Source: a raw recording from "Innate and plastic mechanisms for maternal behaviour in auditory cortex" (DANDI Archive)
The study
Mouse pups away from the nest emit ultrasonic distress calls, and virgin females housed with a mother and litter can come to retrieve them. The authors imaged calcium in excitatory or inhibitory neurons of female auditory cortex while playing pure tones, pup calls, and calls morphed to be faster or slower. 'Prototypical' calls have the most common interval between syllables.

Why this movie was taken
The collection follows cortical responses to sounds across stages of co-housing. Here mouse NV36 (C57BL/6), a co-housed virgin female, was imaged in vivo 24 h after her first retrieval while prototypical calls were played; sound times are not stored. One grey two-photon panel shows a calcium indicator (type not recorded) in excitatory neurons; a cell brightens as calcium rises with firing. The clip covers 0 to 59.14 s, 232 frames at about 3.9 per second, cut from a longer recording (raw frames 57-290 of 1220), so 0 s is not the recording's start. A 3-frame running mean (0.8 s) and slight smoothing blur brief events. Contrast is fixed; motion and bleaching are uncorrected; no scale; orientation may be rotated or mirrored.

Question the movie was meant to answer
Do excitatory neurons in this field change brightness during the period of call playback, and if so which and when?

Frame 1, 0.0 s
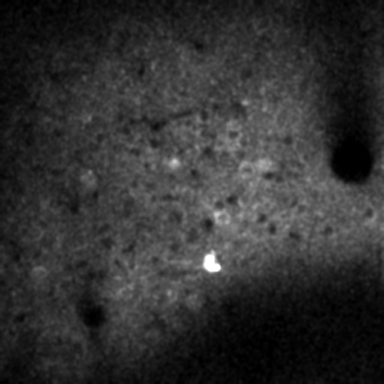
Excitatory neurons of this female's auditory cortex sit in a dense felt of dendrites and axons, the neuropil, which holds indicator too and gives the tissue its diffuse glow. When a neuron fires, voltage-gated channels admit calcium, the indicator binds it, and the soma brightens, then fades over a second or so as calcium is pumped out. Prototypical pup calls reach these cells through the auditory thalamus and recurrent cortical circuits, while local inhibition shapes which of them fire. The recording asks which neurons respond a day after this virgin first retrieved a pup.

At this moment most of the population looks close to rest, with few somata standing out from the neuropil. A pair of adjoining cells near the centre and another above them show as rings, as expected when indicator fills cytoplasm but is excluded from the nucleus. One compact soma farther off is brighter, but a single frame cannot separate firing from high expression. The saturated clump beside the broad dark corner could be a strongly active neuron, an overfilled one or autofluorescent material, and clipping would hide small changes in it. Small dark spots are probably unlabelled somata or capillaries. The large round void and broad dark corner are probably blood vessels, whose blood lacks indicator and absorbs light.

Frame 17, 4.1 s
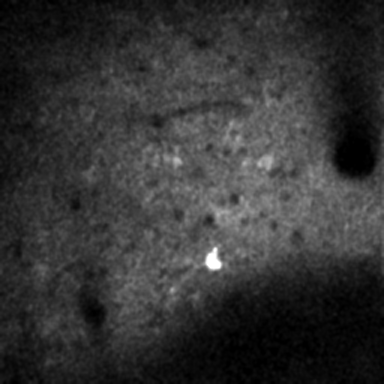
One excitatory neuron, just beside the compact bright soma, probably fired late in this interval. Its cytoplasmic ring is faint at first, becomes clear by 3.3 s while its neighbours hold steady, and is still partly visible at 4.1 s. A short burst admitting calcium would produce this, but the ring also showed weakly at 2.0 s, when the tissue shifted, so a change of depth remains possible. Without sound times, the event cannot be tied to a call.

The rest of the population gives no convincing response. By 4.1 s the brain has moved, sideways and probably in depth: the ringed cells blur together, the saturated clump changes outline, and a thin dark line becomes a longer continuous curve, which supports reading it as a small blood vessel. Breathing or body movement could do this. The fading rings therefore report a different optical slice, not neurons falling silent.

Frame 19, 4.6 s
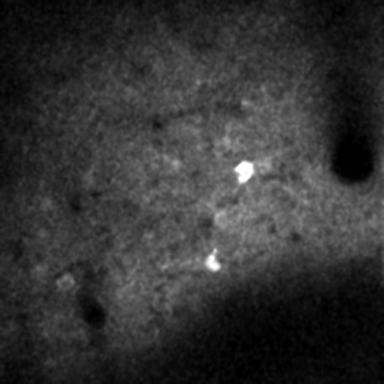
One excitatory neuron fires strongly here, the clearest response so far. Its soma is barely distinguishable from the neuropil at 4.1 s, appears as a cytoplasmic ring around a dark nucleus at 4.4 s, and saturates by 4.6 s. The ring appears while its neighbours, the bright clump and the small vessel hardly change, so firing explains it better than a new depth. A burst of spikes probably drove the calcium influx, and averaging across frames makes the rise look slower than it was. The nucleus vanishing at 4.6 s probably reflects clipping and motion, not calcium entering it.

A second neuron, far from the first and beside a dark, probably vascular gap, brightens more weakly into a ring over the same interval. Shared input could recruit both while most cells stay quiet, but no call can be assigned. By 4.6 s the vessel fades and the clump shrinks, so the tissue has shifted again, making this second response less certain.

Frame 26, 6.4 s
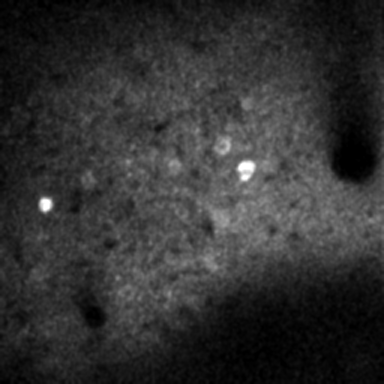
A different excitatory neuron now fires strongly, probably in a burst or run of spikes. It lies at the field's far edge, well away from the saturated clump, near a small dark gap. Its soma is faint through 5.1 s, stands out by 5.6 s, then saturates and stays bright to 6.4 s, while a dim soma nearby hardly changes. That selectivity favours calcium influx over tissue movement, although clipping hides the peak and any early decay. No call can be assigned.

The central neuron that saturated at 4.6 s stays bright and largely saturated through 6.4 s, even though the slice keeps shifting and the small vessel stays blurred. It has held its calcium for nearly two seconds, so it probably fired a run of spikes rather than one short burst. The weaker ring beside the vascular gap fades by 5.6 s, consistent with calcium clearance or defocus.

The clump by the dark corner drops from saturation to a dim remnant between 4.6 and 5.1 s. Calcium is usually cleared, and the indicator releases it, more slowly than that, so loss of focus probably explains much of the fall. Just above the central neuron, a ringed soma sharpens from 4.9 s and strengthens by 6.4 s; with the depth changing, firing there is only possible.

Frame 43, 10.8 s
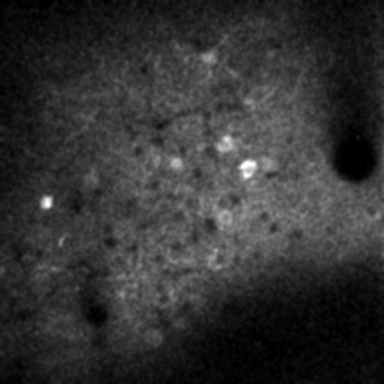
Three excitatory neurons stay strongly active here: the central one that saturated at 4.6 s, the ringed soma just above it, and the far-edge one. The central neuron dips around 6.9 s, recovers and is still bright at 10.8 s. The soma above it brightens steeply between 6.4 and 6.9 s and then holds its level, and the far-edge neuron stays at or near saturation. Plateaus this long outlast the decay of one burst, so repeated spiking probably keeps calcium high in each. Until about 10.5 s the slice lies at another depth, with the vessel and unlabelled cells blurred and the compact soma dimmed, so the dips, and part of the second cell's rise, may be defocus. All three are still bright at 10.8 s, when the vessel and dark cells sharpen again, which favours firing.

A fourth neuron near the upper edge may join them, with its dendrites showing as well as its soma. Thin branches appear at 10.0 s, some around the far end of the small vessel, and by 10.5 s a separate soma nearer the edge stands out with processes radiating from it. By 10.8 s the branches have partly dimmed while the soma stays bright. Calcium entering dendrites through back-propagating spikes or synaptic input could light them up, but the slice is changing depth just then, so a passing optical section through the branches is as likely. No call can be assigned.

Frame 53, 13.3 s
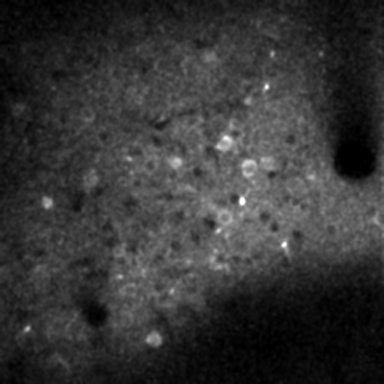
A widespread, nearly synchronous burst of calcium signals appears by 13.3 s, mainly in fine processes rather than cell bodies. Puncta much smaller than somata light up across the field, from near the upper edge to beside the dark corner, having been absent or faint at 12.8 s. The vessel and dark cells stay sharp and in place, so activity explains this better than motion. The puncta are probably dendrites cut in cross-section, perhaps belonging to deeper pyramidal neurons. A shared input, possibly a call, could recruit them together, but none can be assigned. One soma near the dark corner, faintly visible since about 11 s, also brightens clearly, probably by firing.

Earlier, a curved process below the far-edge neuron flashes at 11.3-11.5 s and is mostly gone by 12.0 s, probably a local dendritic event. The far-edge neuron and the central neuron meanwhile dim together by about half, the central one shrinking from a filled soma to a ring around a dark nucleus. With the slice back near its first depth, this is calcium clearing after their long firing ended; the soma above the central cell holds its level and probably keeps firing.

The clump by the dark corner, saturated at the start, is now only a few dim spots although the slice is back near the depth at which it was bright. It has therefore lost calcium, as a living neuron active earlier would, and fixed autofluorescent material would not.

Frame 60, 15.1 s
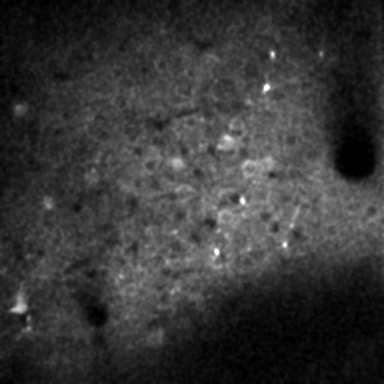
One excitatory neuron, at the far edge of the field near the dark vascular gap, very probably fires a run of spikes. Nothing stands out there at 13.8 s; by 14.3 s a soma with a tapering process is visible, and it is brighter from 14.6 s and holds to 15.1 s. The triangular shape suggests a pyramidal cell with a proximal dendrite, both compartments filling with calcium. The tissue drifts only slightly meanwhile, and most unlabelled cells keep their places, so a change of depth alone is unlikely to bring so bright a cell into view.

The puncta do not vanish together. Several stay bright or strengthen until 14.6 s, so the earlier event was less a brief burst than prolonged dendritic calcium, from repeated input or slow decay. Near the dark corner, one punctum's short tail gives way to a thin straight process on its other side, supporting the dendrite reading; different branches may be loaded in turn, or the slice may cut them slightly differently.

The soma beside that corner fades from 13.8 to 15.1 s, consistent with calcium clearance. No call can be assigned.

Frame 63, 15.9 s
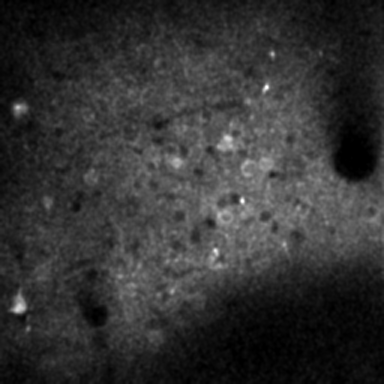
The dendrites lit since 13.3 s are now clearing their calcium. Their puncta dim unequally over this interval: one near the upper edge and the one beside the dark corner fade most, while one next to a dark cell stays bright. Staggered fading is expected if the branches stopped receiving input, or clear calcium, at different times. Near the corner, the thin straight process disappears and a short tail is left on the punctum's other side. The small vessel looks more continuous by 15.9 s and a ringed soma near the centre sharpens, so the slice also creeps slightly in depth, but the unlabelled cells hardly change and this is too small to explain the fading of so many puncta.

A soma at the field's far edge, well away from the pyramidal-shaped cell, brightens steadily and is probably firing. The far-edge neuron that had fired since 5.6 s goes on dimming toward the neuropil, as does the central neuron, now a thin ring. The pyramidal-shaped cell stays bright, so calcium is still entering it about as fast as it leaves. No call can be assigned.

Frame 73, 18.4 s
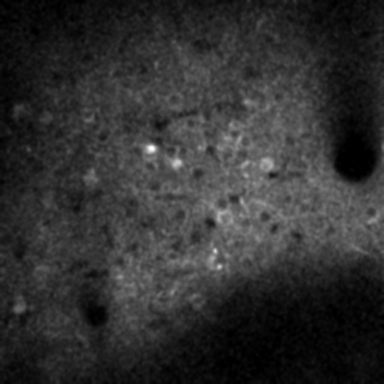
One excitatory neuron near the end of the small vessel very probably fires a burst here. Its soma is indistinguishable from neuropil at 16.4 s, emerges at 16.6 s, saturates by 17.2 s, stays bright through 17.9 s and partly dims by 18.4 s. A bright soma close beside it holds nearly steady, so calcium influx followed by clearance fits better than refocusing; clipping hides the peak. A faint straight process runs near it at 17.7-17.9 s and is lost by 18.4 s, possibly its dendrite or axon. No call can be assigned.

Other neurons return toward rest. The pyramidal-shaped cell and the other far-edge soma both fade after 16.6 s. The soma above the central pair, bright since about 6.7 s, loses most of its signal by 18.4 s, and the central neuron's ring breaks up as its last calcium clears, leaving its touching neighbour as the clearer ring. The vessel and unlabelled cells stay sharp throughout, so these losses report the end of firing rather than a change of depth. The punctum beside the dark cell becomes a short slanting process, supporting the reading of puncta as dendrites in cross-section.

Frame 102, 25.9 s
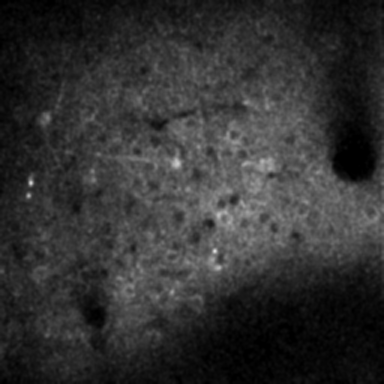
The neuron near the vessel's end clears its calcium: its soma is much dimmer by 19.7 s and almost lost by 21.0 s, while the compact soma beside it stays steady. This supports the burst reading.

Activity then shows mainly in fine processes. Puncta appear toward the far edge at 22.0 s and have mostly faded by 23.3 s, when a long process lights up as far as the ringed soma beside two dark cells; it is gone by 24.6 s. By 25.9 s a straight process near the compact soma and two bright far-edge puncta appear. The tissue is at its steadiest here, with the vessel and dark cells unchanged, so brief calcium entry into separate dendrites or axons fits far better than a depth change. The ringed soma hardly brightens, so the long process may belong to a neuron outside the slice, or carry a local dendritic event.

A small spot in the central cluster also brightens at 21.0 s and soon dims, possibly a brief response. No call can be assigned.

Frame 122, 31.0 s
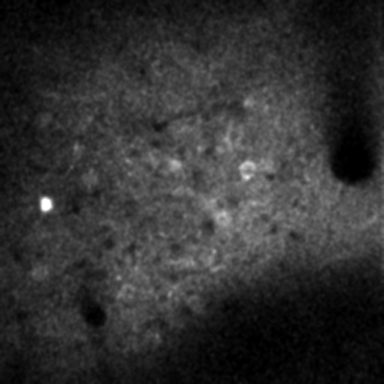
The far-edge excitatory neuron that fired from 5.6 s very probably fires again, in a strong burst or run of spikes. Its soma cannot be told from neuropil at 29.2 s, is bright and uneven inside at 30.2 s, and saturates by 31.0 s, while the compact soma and a dim nearby soma brighten little or not at all. Its place is the same to within a small fraction of a soma, so one cell is active twice about 25 s apart. Such selective, continuing growth suggests calcium accumulating faster than it is cleared, though clipping hides the peak and a depth change may contribute.

Before this, the fine processes go quiet: the straight process is lost by 26.6 s and the two far-edge puncta by 27.6 s, consistent with brief dendritic or axonal calcium. Curved processes and the dim clump beside the dark corner brighten at 29.2-29.7 s and are mostly gone by 30.2 s. The tissue starts to shift at the same moment, after a long steady stretch, so these could be structures passing through the slice rather than a calcium event.

The central neuron shows a brighter cytoplasmic ring by 31.0 s, but its neighbour dims and the unlabelled cells blur, so movement could explain that too. No call can be assigned.

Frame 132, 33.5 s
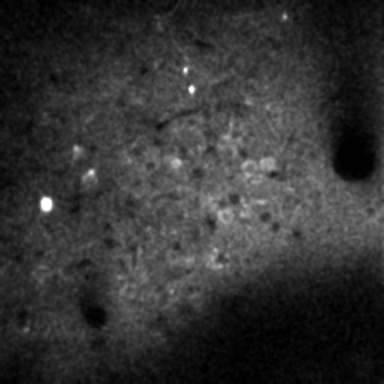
A second excitatory neuron, the dim soma nearest the saturated far-edge cell, probably fires a burst. It stays dim at 31.0 s, gains a small bright spot by 31.5 s and saturates by 32.3 s, then contracts to a slanting process and mostly fades by 33.5 s. Calcium influx and clearance fit, but the tissue blurs around 32.3 s, so a bright dendrite crossing the slice could contribute. The far-edge neuron dims during that blur and recovers by 33.5 s, so its dip is probably defocus; the recovery suggests calcium remained high.

Two puncta beyond the small vessel then brighten together, faint at 32.8 s and saturated by 33.5 s; another shows near the upper edge. They were absent at 31.0 s although the vessel was visible, favouring dendritic or axonal calcium, perhaps in one branch cut twice, over refocusing alone.

The bright central ring fades by 31.5 s and its neighbour reappears as a ring by 33.5 s, supporting movement there. No call can be assigned.

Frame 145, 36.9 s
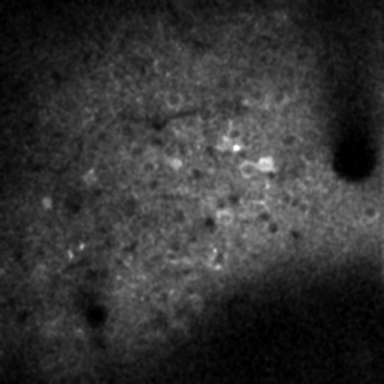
The far-edge excitatory neuron is now clearing its calcium after its strong firing. Its soma is still saturated at 33.5 s, shrinks and dims steadily from 34.1 s, and is only modestly bright by 36.9 s, while the compact soma stays nearly steady. This smooth fall over about three seconds strengthens the firing reading and supports defocus as the cause of its earlier dip. The slow decline could reflect a large calcium load, a slow indicator or a few continuing spikes.

The two puncta beyond the vessel fade by 34.6 s, as brief dendritic or axonal calcium would. A curved process at the upper edge is bright at 34.1-34.6 s and then fades. Near the dark vascular gap, thin processes appear at 35.3 s and leave two puncta.

From 36.4 s, one cell of the central adjoining pair and a small spot in the cluster above it rise together, and both are bright by 36.9 s; the soma's signal about doubles. The vessel and unlabelled cells are steady through this rise, so calcium influx explains it better than refocusing, and shared input could have recruited both. The touching cell's ring and one near the vessel also stand out a little more. No call can be assigned.

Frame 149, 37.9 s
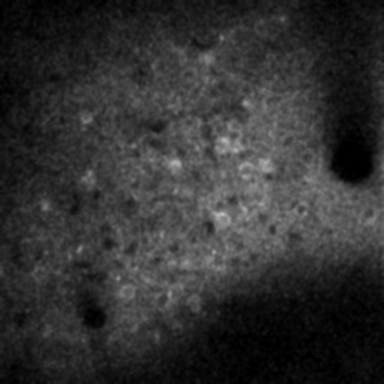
The imaged slice moves to a different depth here, so most of the new change reflects tissue movement rather than firing. Between 37.1 and 37.6 s the small vessel breaks up, several unlabelled cells lose their outlines and the fine process below the central pair disappears, while ringed somata come into view near the dark corner.

The bright cell of the central pair and the small spot above it dim as this happens. Their rise came before the tissue moved, so they probably did fire; the soma falls back to its starting level by 37.6 s, helped by defocus, while the spot declines more gradually, as clearing calcium would. The compact soma stays nearly steady, perhaps because it extends through both depths.

Near the upper edge, a faint soma with branching processes emerges from 37.1 s. It is in the same place as the cell seen at 10.8 s and again appears as the tissue moves, so its branches probably lie at this other depth. That need not exclude calcium: at its first appearance the soma went on glowing and faded slowly for about three seconds after the slice had returned. No new response is convincing, and no call can be assigned.

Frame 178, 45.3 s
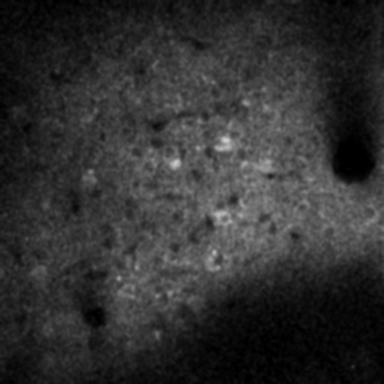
Two neighbouring excitatory neurons very probably fire one after the other. The soma adjoining the central ringed cell, next to a small dark cell, is the one that rose at 36.9 s. It now rises higher, from 39.4 s to a peak at 39.9-40.2 s, is already falling at 40.5 s and is close to its earlier level by 41.5 s, while its ringed neighbour hardly changes, as expected for a brief burst. The soma in the cluster above, active from about 6.7 to 17 s, is dim at 40.5 s, rises from 41.5 s, is brightest at 42.8-44.0 s and has partly faded by 45.3 s. This slower course suggests repeated spikes. The slice shifts a little at 40.2-41.2 s, but both courses outlast that shift.

Fine processes join as the second response rises. Between the large round vessel and the dark corner, a curved process is faint at 41.5 s and saturates at 42.2 s, along with puncta near the smaller vascular gap. By 44.0 s these have dimmed and a separate straight process has lit up; all are nearly gone by 45.3 s. The vessels largely hold their places, so calcium entering dendrites or axons fits best. Shared input could explain the overlap, but no call can be assigned.

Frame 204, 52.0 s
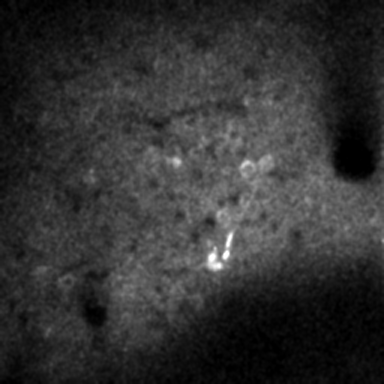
Two excitatory neurons very probably fire in turn, the second accompanied by calcium in a long process as well as in its soma. The first, beside the steady compact soma and probably the cell that burst near 17 s, emerges at 47.6 s, saturates at 48.6 s, shrinks by 49.7 s and is a dim ring by 50.9 s, as expected for influx and clearance.

The second, beside the dark corner and probably the early saturated clump, is dim at 49.7 s but saturated by 50.9 s, when a thin beaded process lights up past the ringed soma as far as the central pair. This may be its dendrite, loaded by back-propagating spikes, but no junction is visible and the far end meets the central pair, so another cell could own it. By 52.0 s a nearer segment saturates while the farther part fades. The slice shifts briefly at 51.5-51.7 s, so a depth change may contribute to that exchange.

The clump's revival supports its being a living, active neuron. The long process at 23.3 s reached the ringed soma from another direction, and the dark-corner soma did not brighten then, so that process probably belonged to a different cell. No call can be assigned.

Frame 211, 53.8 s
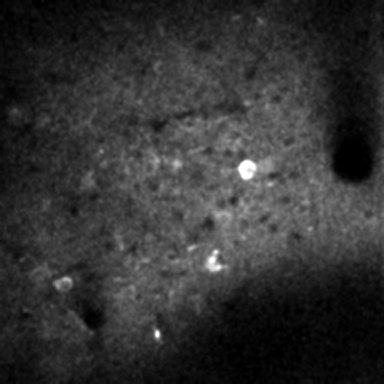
The central excitatory neuron that fired from 4.6 s, one of the adjoining pair, very probably fires a second run of spikes. Its cytoplasmic ring is modest at 52.0 s, brightens stepwise from 52.2 s and saturates by 53.8 s, while the cell touching it does not brighten and the small vessel stays in place. Sustained influx outpacing clearance fits this better than refocusing. The nucleus is nearly masked by 53.8 s, probably by clipping and light from cytoplasm above and below it.

The ringed soma near the smaller vascular gap rises with it, first at 52.2 s and further by 53.8 s. These two cells also brightened together at 4.4-4.6 s, so they may share an input; a common effect of tissue shifts, which preceded both occasions, is the alternative.

The bright process beside the dark-corner neuron is nearly gone by 53.3 s, while that soma dims more slowly. Calcium extrusion scales with membrane surface (PMC2034355), so a thin dendrite should clear faster than a soma, but the lower ringed soma also blurs, so a depth change may contribute.

Puncta near this neuron flash at 52.5-52.7 s, and another beside the dark corner strengthens from 53.3 s, probably in separate dendrites or axons. No call can be assigned.

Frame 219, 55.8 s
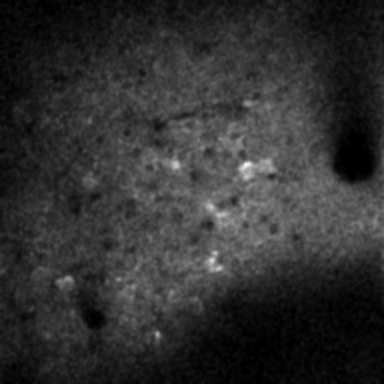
The central excitatory neuron has probably stopped or greatly slowed its firing and is clearing calcium. Its soma is still saturated at 54.0 s, shows its darker nucleus by 54.5-55.0 s, and is only moderately bright and uneven by 55.8 s. This fall over about two seconds supports the earlier firing reading. Its touching neighbour changes little in brightness, though its outline varies from ring to filled. The soma near the smaller vascular gap peaks at about 54.3 s and then declines along with the central neuron. The tissue holds its depth closely over this time, so the paired decline is better read as calcium clearance in both than as defocus.

A slanting process touching the ringed soma beside the dark cells brightens from 54.8 s, is strongest near 55.3 s and has only partly faded by 55.8 s, while that soma changes little. This suggests brief dendritic calcium, either local or in a dendrite passing from another cell. A straight segment along the dark corner brightens at about the same time and is lost by 55.8 s, so shared input is possible. The punctum beside the dark corner fades on its own schedule, suggesting a separate branch. No call can be assigned.

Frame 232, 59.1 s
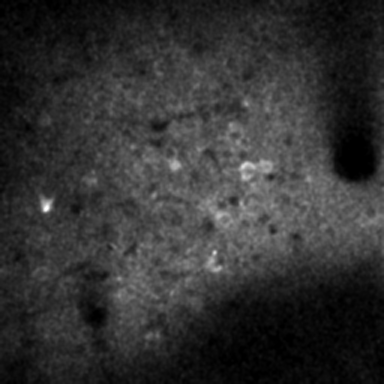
The far-edge excitatory neuron that fired from 5.6 s and again from 30.2 s probably begins a third response as the clip ends. It is indistinguishable from neuropil at 58.6 s but saturated at 59.1 s, with two short processes diverging from its soma, probably proximal dendrites. The slice changes only slightly at this moment and the compact soma stays steady, so rapid calcium influx fits best, but no decay is seen to settle it.

Earlier, several fine processes between the dark-corner neuron and the vascular gap light up together: one punctum grows at 56.8 s and is brightest at 57.3 s alongside short segments, and all are nearly gone by 58.6 s. Nearby somata hardly brighten, so this is probably brief calcium in dendrites or axons.

The central neuron continues clearing calcium, dimming to a ring by 57.3 s. At 59.1 s it brightens partly again while the cell touching it hardly changes, so it may be starting to fire once more, or be refocusing slightly. The soma beside the vascular gap fades to a ring, then is lost.

Excitatory neurons in this field thus change brightness sparsely and at different times, several of them more than once, but whether calls drive them remains unknown.

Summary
Excitatory neurons admit calcium when they spike, so an active soma or dendrite brightens and then dims as calcium is cleared. In this auditory cortex, activity is sparse and staggered: most somata stay near the neuropil level while single cells rise within about a second, some briefly and some for many seconds. The central neuron fires from 4.4 s, stays bright past 10 s, clears by about 16 s, and fires again at 52.2-57.3 s. The far-edge neuron is active three times, at 5.6-15 s, 30.2-36.9 s and from 58.9 s. The soma above the central pair is bright from about 6.7 to 17 s and again at 41.5-45.3 s. The vessel-end neuron bursts at 16.6-18.4 s and 47.6-50 s, and the dark-corner neuron is bright at 0-4.6 s and from about 50.5 s. Fine processes also flash, across the field at 13.3 s and locally near 23, 33, 42 and 57 s. The tissue shifts in depth mainly at 4.1-10.5, 29.4-33 and 37.4-37.9 s, so changes confined to those times are least certain. Overall brightness is stable, with no lasting population change.

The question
The movie answers this partly. Some excitatory neurons do change brightness, most convincingly the vessel-end neuron, the far-edge neuron at 30.2-36.9 s and the central neuron at 52.2-57.3 s. Each rises while a nearby cell or the vessel holds steady, then decays, which favours firing over movement. The long response of the central neuron from 4.6 s is also probable, because it outlasts the shift and fades smoothly once the slice has returned. The dark-corner neuron at 50.9 s is very probable, and the event at 59.1 s less certain because its decay is not seen. Whether calls drive any of them is not answered: sound times are missing, there is no silent comparison period, and no repeated timing stands out. A recording from the same mouse during pure tones shows similar intermittent flashes of somata and processes, so such activity is not specific to call playback. Sparse firing is also usual here: in awake rats, a sound typically drives high rates in under 5% of auditory cortical neurons at any instant (PMC2214813). Nor can the movie show an effect of retrieval experience.

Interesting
1. Fine processes brighten while nearby somata stay quiet (13.3, 23.3, 42.2, 57.3 s), including when the tissue is steadiest. They could carry local dendritic events, or belong to active neurons outside the slice. I am fairly sure of the calcium, unsure of its origin. A similar curved process between the large round vessel and the dark corner lights up in this mouse's recording a day later, so it is probably a lasting branch. Sparse labelling with fast multi-plane imaging would trace it to its cell.

2. A few neurons are active repeatedly while most stay quiet: the far-edge, central, vessel-end and dark-corner cells, and the soma above the centre. They could be call-preferring or simply excitable. Confidence that the same cells return is high, because their positions match; confidence in any tuning is none. Motion-corrected traces aligned to repeated calls, tones and silence would test this.

3. The mouse's own movement could be part of the drive. Many responses begin near a tissue shift, including both times the central neuron and the soma by the vascular gap rise together (4.4 and 52.2 s), though the overlap is not clearly beyond chance. In other mice, ongoing activity of auditory cortical excitatory neurons tracks running speed (PMC10499203), while axial motion can also create false signals, mostly in small structures (PMC7318612). Confidence is low; tracking body movement alongside a calcium-insensitive marker would separate the two.

